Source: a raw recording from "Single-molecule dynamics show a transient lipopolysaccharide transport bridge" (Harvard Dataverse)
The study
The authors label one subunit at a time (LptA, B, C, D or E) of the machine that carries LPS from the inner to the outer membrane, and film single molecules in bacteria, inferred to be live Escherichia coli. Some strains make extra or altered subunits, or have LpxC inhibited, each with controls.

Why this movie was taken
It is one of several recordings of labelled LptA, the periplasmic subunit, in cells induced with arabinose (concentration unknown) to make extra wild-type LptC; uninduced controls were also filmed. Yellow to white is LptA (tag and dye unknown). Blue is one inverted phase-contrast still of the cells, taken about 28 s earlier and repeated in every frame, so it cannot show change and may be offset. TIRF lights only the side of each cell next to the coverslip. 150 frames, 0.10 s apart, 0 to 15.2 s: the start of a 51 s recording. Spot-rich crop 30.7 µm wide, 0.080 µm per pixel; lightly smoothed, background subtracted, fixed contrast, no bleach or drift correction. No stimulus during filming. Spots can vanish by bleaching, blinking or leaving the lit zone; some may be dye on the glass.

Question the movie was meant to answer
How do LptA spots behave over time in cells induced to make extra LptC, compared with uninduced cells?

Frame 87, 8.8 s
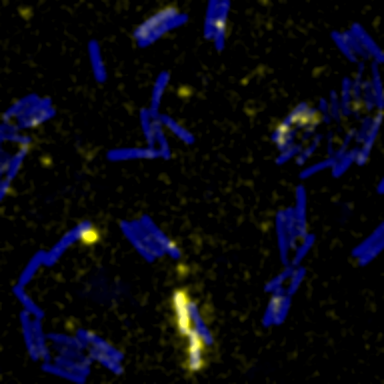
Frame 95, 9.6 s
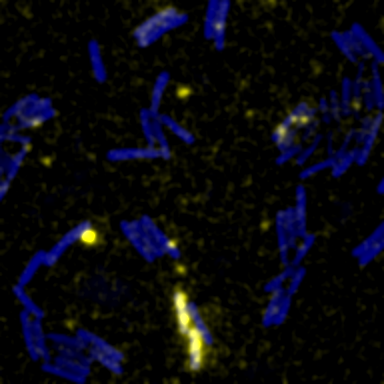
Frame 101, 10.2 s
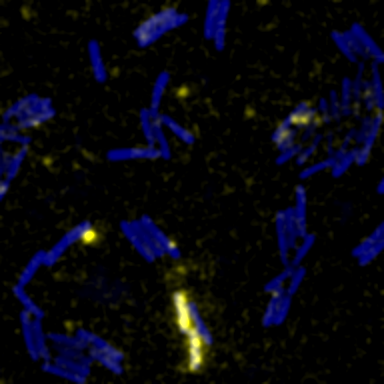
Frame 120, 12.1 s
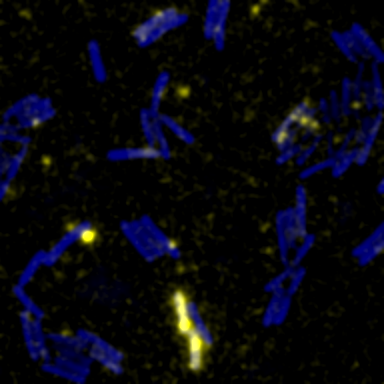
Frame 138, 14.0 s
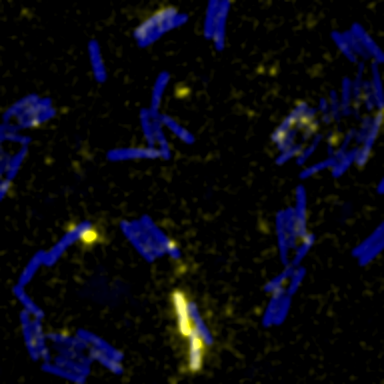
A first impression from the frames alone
Creeping LptA may have two mobilities: fast runs and a slow or paused state. Seen: on the topmost rods LptA covers about 0.7 µm in roughly half a second (8.0-8.5 s), then stays within about 0.2 µm for about a second. In the upper pair it covers about 0.7-0.8 µm in 0.9 s without stopping. Both runs are much faster than the roughly 0.03 µm²/s estimated for the 3.4-6.8 s track, though each is a single excursion. Known: LptC is tethered by one transmembrane helix, while LptB2FG is a large multi-helix complex. Inference: with extra LptC, fast runs could be LptA on surplus free LptC, slow creep LptA on LptB2FGC, and the pause a joined bridge. The earlier notes treat all creeping as one class.

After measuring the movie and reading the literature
Moving LptA varies in speed; two forms unproven
Two LptA molecules really do make sub-micrometre excursions, and moving LptA is not all equally fast, but 1 of the 2 moving tracks in cells without extra LptC was the fastest of all, so a fast form made by extra LptC is not shown.

The tests that would settle the claim could not be run: labelled LptC and LptB, an arabinose series, and an LptC that cannot bind LptA were not among the movies. The first reader proposed that wandering LptA has two speeds, fast on surplus LptC and slow on the larger inner-membrane complex.

Both named excursions are real (2 of 2). On the top rod one compact spot moves 0.65 µm in 0.5 s, then only 0.09 µm net over frames 85-94; in the upper pair a spot moves 0.78 µm in 0.9 s, on a diffuse glow that leaves room for overlap. Drift does not explain them. The pause is slow, not stopped.

Fitted whole, the fast run with its pause gives 0.052, the upper pair 0.053 and the 'slow' earlier track 0.036 µm²/s. A switch inside the top track is marginal (p 0.047-0.062, uncorrected). Twenty simulated tracks of one speed contain so long a run in 34% of trials at 0.036 and 81% at 0.05, but only 4.5% at 0.024.

Moving tracks are 19 of 56 in four induced movies and 2 of 41 in two uninduced ones; each induced movie exceeds both controls. Tracks are not independent, and contrast differs between movies. This is probably the comparison the recordings were made for (inference; the paper could not be opened).

My simplest explanation, one speed for all moving LptA, failed: it is rejected for all 21 moving tracks (p 0.002) and weakly for the 19 induced ones (p 0.021, although BIC prefers one speed). 'Still plus one mobile speed' also fails to reproduce the three-class fit (p 0.0013); adding switching between moving and still in an assumed 30% of moving tracks makes it compatible (p 0.12). Strong switches are seen in 5 of 19 tracks tested, 2 induced and 3 uninduced, though several begin beside glow, where overlap could mimic a stop.

So speeds do vary, but not as proposed. The fastest track, 0.128, is one of only 2 moving tracks in uninduced cells and is visibly a travelling spot; among induced tracks no class near 0.1 is found. Extra LptC is therefore not shown to be needed for fast movement.

Seen: excursions, a still class, a spread of speeds. Untested: what LptA is bound to, and whether the spread is biological or comes from cell curvature, glow and short tracks. Two mobile forms remain possible at about 18%; the test misses most threefold slowings.

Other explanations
1. Two mobile forms (LptA on free LptC, fast; on LptB2FGC, slow), about 18%. For: single mobile D rejected (p 0.002 all, 0.021 induced); three-class fit. Against: fastest track uninduced; intermediate class also in uninduced cells (0.008); 3 of 6 intermediate tracks tested are switchers. The test found 0.1-to-0.03 changes in only 28% of simulations, so it is not excluded. Tests it needs and that could not be run: labelled LptC and LptB tracked alike, arabinose dose, LptC unable to bind LptA; these movies were not available.
2. The top-rod pause is a joined bridge, about 8%. Against: it still moves more than immobile dye. Near-zero stops occur elsewhere (other3 frames 91 and 127; other5 frame 135; other6 frame 19; p 0.002-0.004), but several begin as weak or elongated spots or beside glow.
3. Two molecules blinking alternately: about 8% top rod (for: single 0.35 µm step with amplitude 178 to 257; against: intermediate positions, constant width), about 25% upper pair (many-molecule glow).
4. Speed spread from geometry or tracking (curved surface seen in projection, leaving the lit zone, glow, linking): not excluded and could cause much of the heterogeneity.
5. Drift: under 2%; reference spot varies only 0.04 and 0.025 µm.

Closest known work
Nearest paper actually opened on the Lpt machine: PMC11898776. It cites the source as having detected bridge formation by single-molecule experiments; itself maps where LPS is delivered; no LptA tracking in the passages read.
PMC10842706 (source; could not be opened): same data.
PMC5147803 (opened in part): nearest in method; single-molecule tracking of TonB and FepA in E. coli membranes, both confined; other proteins.
PMC12498426 (opened): cites the source for LPS lengthening bridge life; NMR of LptC.
PMC9997658 (ExTrack; search result only): a method for short noisy tracks.
PMC10794137, PMC12738788, PMC13742822 (abstract only): structures and inhibitors; passages read report no LptA mobility.
Left as new: no established result. At most, the speed spread among moving LptA, whose cause is untested and which the unread source may already plot.

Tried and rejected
Rejected by my own test: 'one diffusion coefficient fits all moving tracks'. Also withdrawn: the suggestion that the jump at other5 frame 135 carries the pooled fast class; removing that track leaves p 0.0025, and the fast track is a different, visibly moving one.
Drift. Repeated frames: every successive frame differs. Saturation: masked; 0-6 pixels in these spots. Negative control: 24 off-cell dye tracks, median D 0.00001, largest switch score 4.15 at the simulated 95% limit of 4.14. Positive control: simulated 0.1-to-0 stops found in 95%, 0.1-to-0.03 in 28%. Threshold check: mobile fraction stays higher in each induced movie than in both controls at D cuts 0.005, 0.01 and 0.02. Same-site collapse: 19 mobile tracks against 21 static sites induced, 2 against 17 uninduced. Fisher p 0.0004 treats tracks as independent; indicative only.
PROCESSING: the 100 ms exposure blurs fast movers, so molecules well above 0.1 µm²/s would be under-detected; the projection shortens motion around the cell; spot-rich crops, per-movie contrast and a 15 s excerpt bias which tracks are long enough. The smoothing and background subtraction cannot create the excursions, because off-cell spots stay still. They could add to the spread of D.

